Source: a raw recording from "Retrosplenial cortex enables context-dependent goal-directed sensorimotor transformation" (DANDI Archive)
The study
Thirsty head-fixed mice can earn water by licking within 1 s of a brief whisker deflection, but only during one of two background noises; licking after a tone is always rewarded. The authors ask how context changes cortical activity flow from sensation to movement.

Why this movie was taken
One of many sessions combining widefield imaging with a blue laser spot aimed at one cortical site per trial to excite inhibitory neurons (VGAT-ChR2, inferred); not chosen for its content. Awake mouse, left dorsal cortex through the skull, jRGECO1a dF/F (brighter = more population calcium; blood volume also contributes, uncorrected). Anterior right, lateral up, midline along bottom; top right is outside the brain. Single cells are unresolved. Four 5 s trials are joined, so the picture jumps at 5, 10 and 15 s; 0.1 s per frame (5 averaged). Pixels 27.8 µm before 2x enlargement. Laser: 1-2 s, control site off left edge, with whisker deflection at 1 s (brown noise, unrewarded); 6-7 s at x 16%, y 60% (pink noise, rewarded context); 11-12 s at x 94%, y 46%; 16-17 s, control site. The last three have no stimulus. No lick response recorded in any trial; other movements unlisted. A bright spot under the laser would be light artefact.

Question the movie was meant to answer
Does cortical signal change around the whisker deflection and each laser period, where, and for how long?

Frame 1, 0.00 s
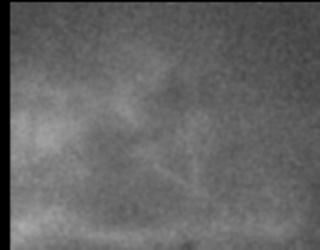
The cortex here is a sheet of excitatory neurons held in check by local GABAergic interneurons, and jRGECO1a reports its summed calcium, with some blood-volume contribution. From other work, a whisker deflection travels through brainstem and thalamus to the whisker somatosensory (barrel) cortex, which lies laterally. It then spreads to secondary somatosensory cortex and to whisker motor cortex nearer the midline. In trained mice, when the context calls for a lick, activity also recruits frontal and tongue-jaw motor areas. Blue light on ChR2-expressing interneurons should make them release GABA and silence nearby pyramidal cells, testing whether that site is needed. In this first trial the deflection comes under unrewarded brown noise, with the laser on a control site outside the view, so any sensory response should be largely spared.

Before the stimulus, the cortex is awake but uneven. Signal is moderately higher in posterior cortex, probably visual and neighbouring association areas, and along the posterior midline, probably retrosplenial cortex, with a weaker patch more laterally. Lateral and frontal regions are lower, and no compact focus suggests a whisker response. This pattern probably reflects ongoing spontaneous or arousal-related activity. The thin branching lines centrally are probably vessels, where blood changes can mimic neural signal.

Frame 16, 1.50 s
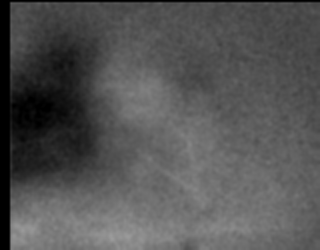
Whisker cortex answers the deflection briefly, just as the control light starts to suppress posterior cortex. At 1.00 s a compact focus appears at the whisker point of primary somatosensory (barrel) cortex, and it is gone by 1.20 s. It stands out from the surrounding tissue by only about 0.5%, but that is the sharpest local rise there in the whole clip. Another deflection in this mouse evokes a focus at the same place and time, so thalamic input exciting barrel pyramidal cells is the likely source. No clear rise follows in secondary somatosensory or whisker motor cortex. Probable tongue-jaw cortex falls from 2.5 to 0.6% by 1.40 s, more than frontal cortex does; a transient orofacial decrease after whisker input is known in trained mice (PMC8285666).

At 1.10 s the posterior and lateral edge, nearest the off-field light, drops by about 2%, while a compact patch in probable visual cortex stays active until 1.30 s. By 1.50 s that patch is lost too. The same control light dims this edge within 0.1 s in another session of this mouse and in a second mouse, but not in a calcium-insensitive recording. Scattered light driving ChR2-expressing interneurons is therefore likely, more so than blood or optical artefact. Seeing the light is a weaker alternative. The control site is not neutral. The retrosplenial band is largely spared, barrel cortex settles below its prestimulus level, and frontal cortex shows no lick-like recruitment.

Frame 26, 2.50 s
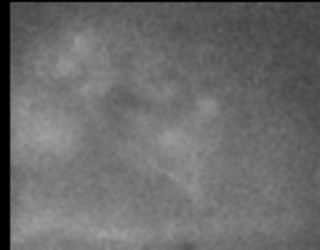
Posterior cortex stays far below baseline for as long as the control laser is on, then recovers quickly. The suppression is deepest between about 1.7 and 2.0 s and touches the posterior retrosplenial band briefly at 1.90 s. By 2.20 s, soon after light-off, only a weaker medial remnant is left. At 2.50 s probable visual cortex is back at its prestimulus level of about 3%, patchy and without overshoot, so this is recovery and not rebound. Pyramidal cells probably resume firing as GABA release stops, their thalamic and recurrent input still intact. A visual response to the light ending could add to it. Recovery within a few hundred milliseconds is too fast for blood volume to dominate.

Probable barrel cortex falls almost to baseline by 1.70-1.80 s. A patch returns just anterior to the whisker point by 2.00 s, brightens at 2.20 s with a compact anterior focus, then breaks into scattered spots. The brief evoked focus at 1.00-1.10 s was over long before this, so the later activity is more likely spontaneous, movement-related or released from inhibition as the light ends. Frontal cortex remains unrecruited.

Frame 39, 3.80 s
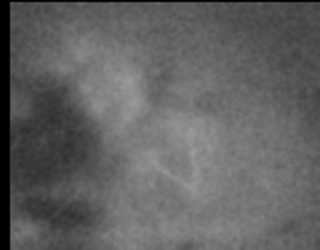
Posterior cortex falls well below baseline again, now nearly two seconds after the laser ended and with no listed stimulus. First, its recovered activity fades to a widespread low by 2.90 s. The probable visual cortex then rebuilds a patch that is brightest and most compact at 3.60 s, alongside a focus in central, probably somatosensory, cortex. By 3.80 s that posterior patch has collapsed by about 3%, and a second trough cuts into the probable retrosplenial band, while the more lateral patch, probably near barrel cortex, strengthens.

A drop this fast fits a synchronized loss of pyramidal firing better than blood volume. It may be a spontaneous down-state after a population burst, as in quiet wakefulness, an after-effect of the earlier suppression, or be tied to an unlisted movement or visual input. I cannot separate these. In awake mice, slow oscillation bouts are known to be shared by visual and retrosplenial cortex (PMC12894671), which would fit the paired troughs.

Fast dips therefore occur without light, so a dip alone does not prove inhibition. The suppression during the control laser still differs from this one: it held for about a second and began at the edge nearest the light. Frontal cortex brightens only mildly and diffusely, without a focal lick-like response.

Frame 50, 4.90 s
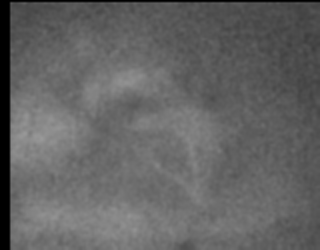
Posterior cortex passes through two synchronized low-activity episodes with no laser or listed stimulus, then becomes active again. Probable visual cortex reaches its deepest trough at 4.00 s, partly recovers by 4.20 s, and drops again at 4.30-4.50 s over a smaller area. By 4.70 s it is near its surroundings, and by 4.90 s a moderate patch has re-formed. Pyramidal cells are probably pausing and resuming together through thalamocortical and local inhibitory loops. Swings within 0.2 s are too fast for blood volume alone.

The posterior retrosplenial band dips with them, at 4.00 and again at 4.30 s, and recovers in between, before strengthening by 4.90 s. Slow bouts near 5 Hz shared by visual and retrosplenial cortex are known in awake mice (PMC12894671), and this may be one, although ten frames per second can barely resolve that rate. Central somatosensory cortex peaks at 4.30-4.40 s while posterior cortex is low, so the drop is regional. Near barrel cortex, activity fragments, then forms an arc beside a brief local trough. Frontal cortex stays unrecruited.

Each trough lasts a few tenths of a second, so these episodes are briefer than the suppression that filled the control laser.

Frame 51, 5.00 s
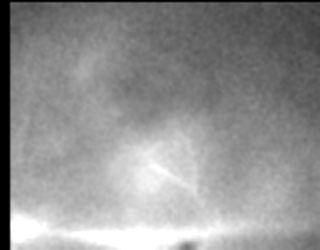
The cortex is now in a different state because a new trial begins here, in the rewarded pink-noise context; the jump from the last frame is a cut, not a 0.1 s response. Neither laser nor stimulus is due before 6 s, so this is ongoing activity.

Medial and central cortex carry most of the signal: a broad patch, probably in limb and trunk somatosensory cortex, with weaker elevation in medial frontal, probably secondary motor, cortex. The posterior visual patch no longer stands out, and lateral cortex, including probable barrel cortex, is comparatively low. Limb movement or raised arousal could produce this pattern, but neither is listed, and one trial cannot attribute it to context.

Blood probably contributes more here than before. The midline strip, where the large sagittal sinus runs, is saturated, and a central vessel outshines the tissue around it, as expected if blood volume or brain position differs from baseline. The diffuse central patch is more plausibly neuronal, though its size is uncertain.

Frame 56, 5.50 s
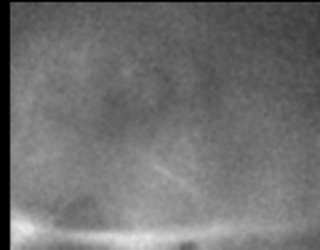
The dorsal cortex is winding down from the elevated state in which this trial opened, before any laser or stimulus. Probable limb and trunk somatosensory cortex loses its broad peak steadily, leaving a weak remnant by 5.50 s, and medial frontal cortex fades with it. Pyramidal firing there has probably dropped, with jRGECO1a's slow decay smoothing the fall, as might follow the end of an unlisted movement or arousal bout. Because most of the field and the midline sinus dim together, blood volume or brain position probably contributes to the general decline.

Two changes are more local. Lateral cortex, around probable barrel cortex, deepens into a trough by 5.20-5.30 s, then becomes shallower and patchy. Probable retrosplenial cortex begins to dip near the midline at 5.30 s and holds a compact trough by 5.50 s, resembling that region's earlier spontaneous dip. Since these pauses precede the 6 s laser, a posterior dip during it will not by itself prove inhibition.

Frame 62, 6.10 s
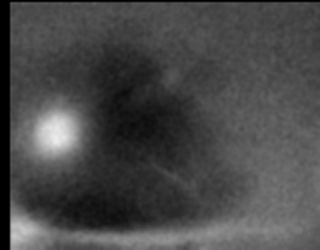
Cortical activity collapses across posterior and central cortex as the laser comes on over probable visual cortex. Just before, only shallow pauses are present: the retrosplenial trough fades, reappears further forward at 5.70 s and fades again, while a trough persists between visual and barrel cortex. The light is already on at 6.00 s, when signal has begun to fall, most of all at the whisker point of barrel cortex. By 6.10 s barrel, limb and trunk somatosensory, and retrosplenial cortex have each lost about 3-4%, and whisker motor cortex about 2%. Anterolateral motor cortex hardly changes.

ChR2-driven GABA release probably stops pyramidal firing near the light, and withdrawn excitation quiets connected areas; in VGAT-ChR2 mice such loss of firing is known to spread beyond the lit tissue, to a millimetre or more (PMC6892606). Scattered light may widen the effect further. The fall is too abrupt for blood volume, and deeper and broader than this trial's earlier pauses, so light drive is likely. A coinciding down-state or reaction to seeing the light remains possible.

Inhibition directly beneath the laser is unreadable because light artefact, probably including the photoswitching that blue light causes in jRGECO1a (PMC4846379), hides it.

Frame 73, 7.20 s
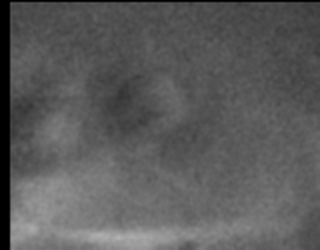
Cortical suppression contracts to the laser's surroundings, then lifts quickly after light-off. Medial motor and anterior retrosplenial areas regain much of their signal by 6.20-6.60 s with the laser still on. Barrel cortex does not: after a partial lift at 6.20 s, its whisker point and the tissue just anterior sink again and stay about 3% below their pre-laser level, lowest at 6.90-7.00 s. By then low signal rings the laser and includes posterior retrosplenial cortex. Sustained GABA release, with lost excitation from the silenced patch, probably holds these neighbours down. Light artefact may have masked the inner part of the ring until the spot weakened, so its late deepening there is uncertain. The wide collapse at 6.10 s thus had two parts: a brief far-reaching one, perhaps a network response or coinciding down-state, and a lasting one near the light.

Release is fast: within 0.1 s of light-off barrel cortex regains more than half of its loss and posterior retrosplenial cortex nearly all. By 7.20 s the retrosplenial area is only back at its pre-laser level, so rebound is not shown, while barrel cortex still lags. Shallow troughs also remain posterolaterally. Faint signal at the laser site could be returning activity or lingering jRGECO1a photoactivation. Frontal cortex shows no focal recruitment.

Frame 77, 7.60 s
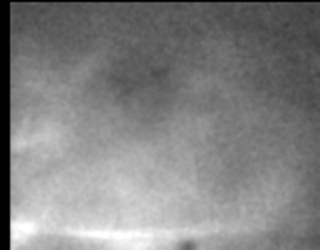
Dorsal cortex moves into a broad active state over half a second after the laser ends. Probable visual cortex refills from 7.40 s. Signal then rises sharply between 7.50 and 7.60 s across retrosplenial, visual, and limb and trunk somatosensory cortex, and more weakly in medial frontal cortex. Such a delayed, wide rise suits arousal or an unlisted movement better than rebound confined to the inhibited site. The midline sinus brightens too, so brain motion or blood probably adds to it, although blood volume alone should not jump in 0.1 s.

The faint spot near the laser site is gone by 7.30 s, and the patch that forms later lies further posterior, so the spot was a brief return of activity or fading photoactivation. Barrel cortex stays low through 7.40 s, but by 7.60 s its whisker point has risen to 2.7%, above its pre-laser level. A shallower trough remains just anterior and lateral to it. A pause that outlasts the light by half a second is long for direct GABA release, so local network dynamics are likelier. Lateral frontal cortex stays low.

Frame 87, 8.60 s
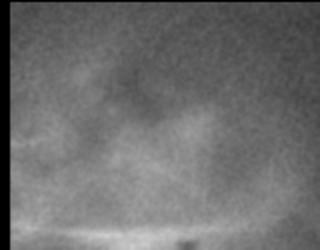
Somatosensory cortex now activates in bursts, first as small foci and then as a wide surge, over a second after the laser ended. As the broad activity sags, a compact population brightens in probable limb cortex at 7.80 s. Another fires from 7.90 to 8.10 s at the whisker point of barrel cortex, where signal reaches about 4% although no whisker was deflected; unlisted whisking could drive it. It fades by 8.40 s. The surge peaks at 8.30 s, when the midline sinus saturates and a tributary vessel brightens with it. That vascular flash probably reflects brain movement or a pressure change, perhaps with an unlisted body movement. By 8.40 s the vessel has faded, but a limb and trunk focus persists, so it is more plausibly pyramidal firing; only a weak remnant is left at 8.60 s.

The trough just anterior and lateral to the whisker point, in anterior barrel or face cortex, stays low through these bursts. Barrel cortex is therefore split, its posterior part firing while its anterior neighbour is quiet. The active borders suggest local, possibly surround, inhibition rather than lingering laser-driven GABA release. Lateral frontal cortex stays unrecruited.

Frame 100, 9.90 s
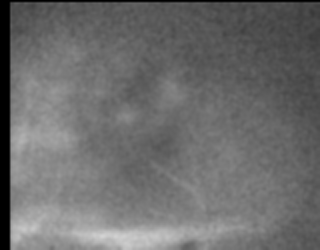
Cortical activity has shifted from the somatosensory surge to brief local bursts, with posterior cortex now relatively active. The limb and trunk population fades through 8.80 s, and a compact medial central focus at 9.00 s has given way to low signal by 9.20 s. Pyramidal cells probably fire in short, local volleys here, curtailed by feedback inhibition or the loss of recurrent drive. Probable visual cortex, close to the earlier laser site, holds a patch from 8.80 to 9.50 s, weakens at 9.70 s and strengthens again by 9.90 s, so no lasting suppression is evident there.

The trough near barrel cortex breaks up at 9.00-9.20 s, returns by 9.50-9.70 s, then gives way to two small foci at 9.90 s. This waxing and waning, two to three seconds after the laser, supports spontaneous network dynamics over lingering GABA release. Central vessels stand out as surrounding tissue dims, probably reflecting a slower blood or brain-position component. Frontal cortex brightens only diffusely around 9.00 s, without a focal lick-like response.

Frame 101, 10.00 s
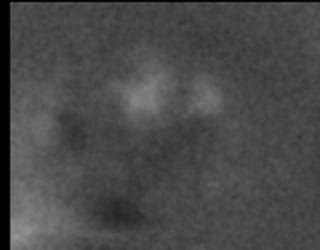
The cortex starts a new trial here, so its changed pattern follows a cut and is not a 0.1 s response. Laser light is not due until 11 s, over frontal cortex, and no whisker stimulus is given.

Two compact populations are active in lateral cortex: a larger one in anterior barrel cortex, just in front of the point that answered the deflection in the first trial, and a smaller one further forward, probably in tongue-jaw somatosensory cortex. Pyramidal cells there are probably firing together, either spontaneously or from unlisted whisking, facial or jaw movement. Foci like these form without a deflection, so a focus counts as evoked only when its place and timing both fit the stimulus, as they did at 1.00 s.

Probable retrosplenial cortex holds a deep trough near the midline, and a shallower one lies between visual and barrel cortex, while the posterior medial edge is moderately active. The midline sinus and central vessel no longer stand out, so blood or brain position probably contributes less. Frontal cortex is near uniform, a useful baseline for the coming laser.

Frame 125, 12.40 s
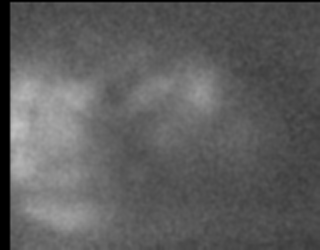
Tongue-jaw and frontal cortex quieten as the frontal laser begins, while posterior cortex becomes active half a second later. Before light-on, the two lateral foci go by 10.40 s and shifting troughs replace them, but by 10.90 s central and frontal signal has recovered. The light artefact is visible at the frontal edge from 11.00 s. Over the next 0.3-0.4 s tongue-jaw somatosensory cortex falls from about 0.9 to -0.9%, with smaller falls in tongue-jaw and anterolateral motor cortex, and low signal spans central to frontal cortex. Local GABA release, with less frontal drive to somatosensory areas, would explain the timing, but the earlier pauses were of similar size, so one trial cannot exclude a spontaneous one.

Probable visual cortex brightens from 11.50 s, peaks near 11.80 s with a sharp edge and fades by 12.20 s. The mouse may be seeing the light, or arousal may be rising. Posterior cortex is not suppressed here, which argues against seen light as the cause of the suppression under the control laser.

After light-off, between 12.20 and 12.40 s, tongue-jaw cortex jumps from near zero to about 3%, anterior barrel cortex fires, and visual and retrosplenial cortex strengthen. Tongue-jaw motor cortex rises mildly and more anterior frontal cortex stays low. This could be rebound in areas the light had quietened, but its reach into posterior cortex suits a network-wide surge.

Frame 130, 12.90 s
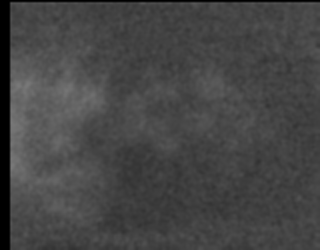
The posterior and somatosensory surge that followed light-off is ending, and its parts shut down in different ways. Probable visual and retrosplenial cortex hold most of their activity through 12.50 s, then fade steadily from 12.60 s, leaving only a mild posterior elevation by 12.90 s. Pyramidal firing there has probably dropped, with jRGECO1a's slow decay smoothing the fall.

Anterior barrel cortex, just in front of the whisker point, stops more abruptly: it is active at about 2% at 12.60 s, cut by a trough at 12.70 s, and slightly below zero, some 0.7% under its surroundings, at 12.80 s, while a small focus appears just medial to it. By 12.90 s the trough is largely gone. Such a brief pause straight after activation suits feedback inhibition or a local down-state, nearly a second after the laser; blood volume is too slow. The tongue-jaw somatosensory focus lasts until 12.70 s, then weakens.

Frontal cortex stays low and featureless, showing neither rebound nor lick-like recruitment, which supports reading the surge as a transient network event.

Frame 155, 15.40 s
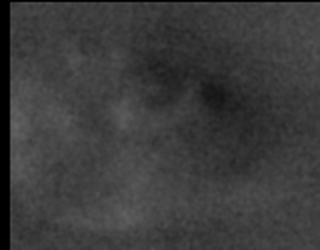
Somatosensory cortex alternates between local pauses and bursts, more than a second after the frontal laser ended. Probable barrel cortex drops into a trough of about -1.4% at 13.30 s, with an active rim on its anterior-medial edge. The trough has lengthened by 13.70 s, when another lies near the midline and central cortex between them is active. By 14.20 s foci fire where barrel cortex was low, growing into a broader patch by 14.60 s that peaks near 2% at 14.90 s, while low signal appears further anterior. This may be a travelling pause-then-burst wave, or separate pauses in neighbouring areas. Barrel cortex, which had briefly recovered after its pause at 12.80 s, has therefore paused again, as part of a longer fluctuation.

A new trial begins at 15.00 s, with a compact focus just anterior to the whisker point and a probable retrosplenial patch. Barrel cortex falls into a shallow trough at 15.20-15.30 s, and posterior retrosplenial cortex dips with it. By 15.40 s the whisker point is recovering and the deepest pause lies further forward, between tongue-jaw somatosensory and motor cortex. No laser is on, so probably synchronized pyramidal silence, too quick for blood volume alone, arises spontaneously or with unlisted movement. Any fall after 16 s must be judged against this.

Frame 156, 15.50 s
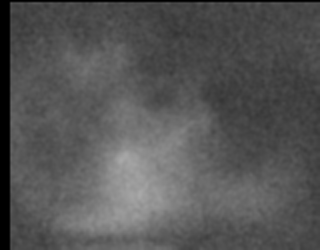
Medial cortex switches on abruptly, half a second before the laser is due. Within 0.1 s, signal rises by about 3% across probable limb and trunk somatosensory cortex and into retrosplenial cortex, with weaker rises in medial frontal, probably secondary motor, cortex and in a patch posterior to barrel cortex. Thalamic or recurrent excitation probably recruits these pyramidal populations together, as an unlisted limb movement or arousal bout might. The pattern resembles the 7.60 s surge, but here the midline sinus stays comparatively dim. Blood volume or brain movement is therefore a less likely main source, although a faint vessel-like line crosses the anterior edge of the active area.

The whisker point of barrel cortex joins in, rising from 0.4 to 1.6%, so its recent pause is over. The area further forward, toward tongue-jaw cortex, rises too but stays near the field average. Lateral frontal cortex stays low, with no focal lick-like recruitment. Because this rise precedes the light, its later decay could mimic laser suppression after 16 s.

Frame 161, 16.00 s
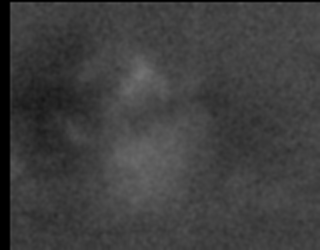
The medial surge decays as the control laser comes due, and posterior cortex slips with it. Limb and trunk somatosensory cortex stays strong through 15.60 s, then fades gradually; its retrosplenial extension weakens by 15.70 s and medial frontal cortex by 15.90 s. Recurrent drive is probably running down before the light, so that decline is not laser suppression.

The whisker point of barrel cortex stays active at about 2% from 15.50 to 15.70 s and then fades as well. Small foci and curved bands surround a shallow trough just anterior to it, and by 16.00 s a compact population fires on its anterior and lateral side without a deflection. Local excitation probably shifts between neighbouring patches.

Probable visual cortex and its lateral neighbours dim from 15.70 s. At 16.00 s, as the light begins, they lose a further 0.5-1%, leaving a small active remnant, but limb and barrel cortex fall by similar amounts in the same step. This frame alone therefore cannot tell light from the decaying surge. The start at the posterior edge does resemble the first control laser, where scattered light driving GABA release is the likelier cause.

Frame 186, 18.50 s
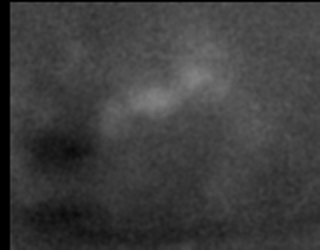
Posterior cortex is held far below baseline through the control laser, while somatosensory cortex bursts once the light ends. By 16.10 s visual and lateral posterior cortex have dropped together, and from about 16.5 to 17.1 s the signal sits at or near the bottom of the display, so its true depth is unknown. At 17.20 s, after light-off, a compact core remains inside visual cortex; it shrinks and is gone by 17.60 s, and cells there are active at 18.10 s. This matches the first control trial, here without a deflection, and is broader and longer than the spontaneous dips, so light is the likelier trigger. Scattered light driving GABA release is favoured, because the same light gives a similar fast drop in other sessions.

Barrel cortex is not spared: its whisker point sinks to about -1.7% by 16.90 s, returning at 17.20 s. A strong burst then spreads forward into tongue-jaw somatosensory cortex, peaking above 3% at 17.40 s and reaching tongue-jaw motor cortex more weakly, before fading by 17.90 s. This may be rebound as inhibition nearby ends (known in VGAT-ChR2 mice, PMC6892606), or an unlisted orofacial movement, since no lick was recorded.

By 18.50 s visual and posterior retrosplenial cortex have fallen again, as at 3.80-4.00 s, perhaps an after-oscillation, while an active band spans anterior barrel and tongue-jaw cortex.

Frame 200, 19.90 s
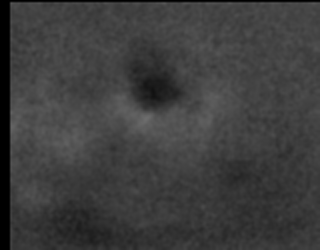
The active somatosensory band burns out, and anterior barrel cortex ends the movie in a deep, compact pause, almost 3 s after light-off. The band shrinks to one focus by 18.70 s and fades as the whole field dims toward 19.00 s. Cells just anterior to the whisker point then fire again as a focus at 19.20-19.40 s, while tongue-jaw cortex further forward is low. By 19.70 s a trough opens among several small foci, and by 19.90 s it has reached about -1.7%, with an active medial rim. The whisker point itself, just posterior to the trough, is mildly active, so the pause takes only part of barrel or neighbouring face cortex. Pyramidal cells there probably fall silent together after the burst, through feedback inhibition or a local down-state; lingering laser-driven GABA release is unlikely so late.

Probable visual cortex leaves its dip only briefly, at 18.60 s, then sinks with the rest of the field to about -1.5% by 18.90-19.00 s, before becoming moderately active by the end. Posterior retrosplenial cortex falls furthest, to below -2% at 18.90 s, and is still low at 19.90 s. Because frontal cortex dims by about 1% at the same time, a slow blood or brain-position component probably contributes to this fall. Frontal cortex shows no lick-like recruitment.

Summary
Dorsal cortex is a sheet of excitatory networks held in check by GABAergic interneurons, and jRGECO1a shows its regions rising and pausing semi-independently within 0.1-0.5 s, too fast for blood volume alone. In trial one, barrel cortex gave a small, brief focus at the deflection (1.0-1.1 s) while posterior, probably visual, cortex fell from 1.1 s, recovered by 2.5 s, and dipped again at 3.8-4.0 and 4.3-4.5 s. Trial two opened in a raised medial somatosensory state with vascular signal (5.0 s). Signal collapsed widely at 6.0-6.1 s with the posterior laser, then stayed low around the site, including barrel cortex, until 7.0 s, and gave way to surges at 7.6 and 8.3 s. In trial three, tongue-jaw and frontal cortex quietened as the frontal laser began (11.0-11.4 s), visual cortex brightened later (11.5-12.0 s), and a surge followed light-off (12.3-12.5 s). In trial four, a medial surge preceded the light (15.5 s), visual cortex fell from 16.0-16.1 s and recovered by about 17.6-18.1 s, and tongue-jaw cortex burst after light-off (17.2-17.6 s). Lateral somatosensory cortex alternated between bursts and pauses, ending in a deep trough in anterior barrel cortex (19.9 s). No focal lick-like frontal recruitment appeared, consistent with no recorded licks.

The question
Yes, with limits. After the deflection, a focus about 0.5% above its surroundings appeared at the whisker point of barrel cortex and lasted about 0.2 s; its place and timing match another deflection in this mouse. No clear spread to secondary somatosensory or whisker motor cortex followed. Control light lowered posterior cortex at about 1.1-2.3 s and 16.0-17.5 s, and similar drops within 0.1 s under the same light occur in other sessions but not in a calcium-insensitive recording. The posterior laser brought a brief wide loss and a trough of about 3% in barrel and neighbouring cortex for its full second, lifting mostly within 0.1 s; artefact hides the cells beneath it. The frontal laser coincided with a fall of 1-2% in tongue-jaw and frontal cortex over 0.3-0.4 s, no larger than earlier pauses. One trial per condition, spontaneous events of similar speed and uncorrected blood signal limit firm causal claims.

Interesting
1. The control site is not neutral: visual cortex fell in both control-laser trials (1.5, 16.4 s) and dipped again afterward (3.8, 18.5 s). Scattered light driving GABA release is likely, because the drop begins at the edge nearest the light in the first trial and recurs across sessions; seen light is less likely, as visual cortex brightened under the frontal laser. The later dips may be after-oscillations. Compare ChR2-negative jRGECO1a mice and shielded light across many trials.

2. Cortex just anterior to the whisker point formed compact troughs with active rims, often following bursts (12.8, 13.3, 19.9 s), sometimes while the whisker point itself was active (7.9, 19.9 s). Feedback inhibition or local down-states could sculpt these, perhaps with whisking. I am confident of the pattern, less so of neuronal silence. Test with silicon-probe recordings, whisker video and hemodynamic correction.

3. Tongue-jaw somatosensory cortex burst soon after light-off in two trials (12.3-12.6, 17.2-17.6 s) without a recorded lick. Rebound from inhibition or unlisted orofacial movement could explain it; confidence in either is low. Align many light-off times to jaw video, with light-free trials as control.

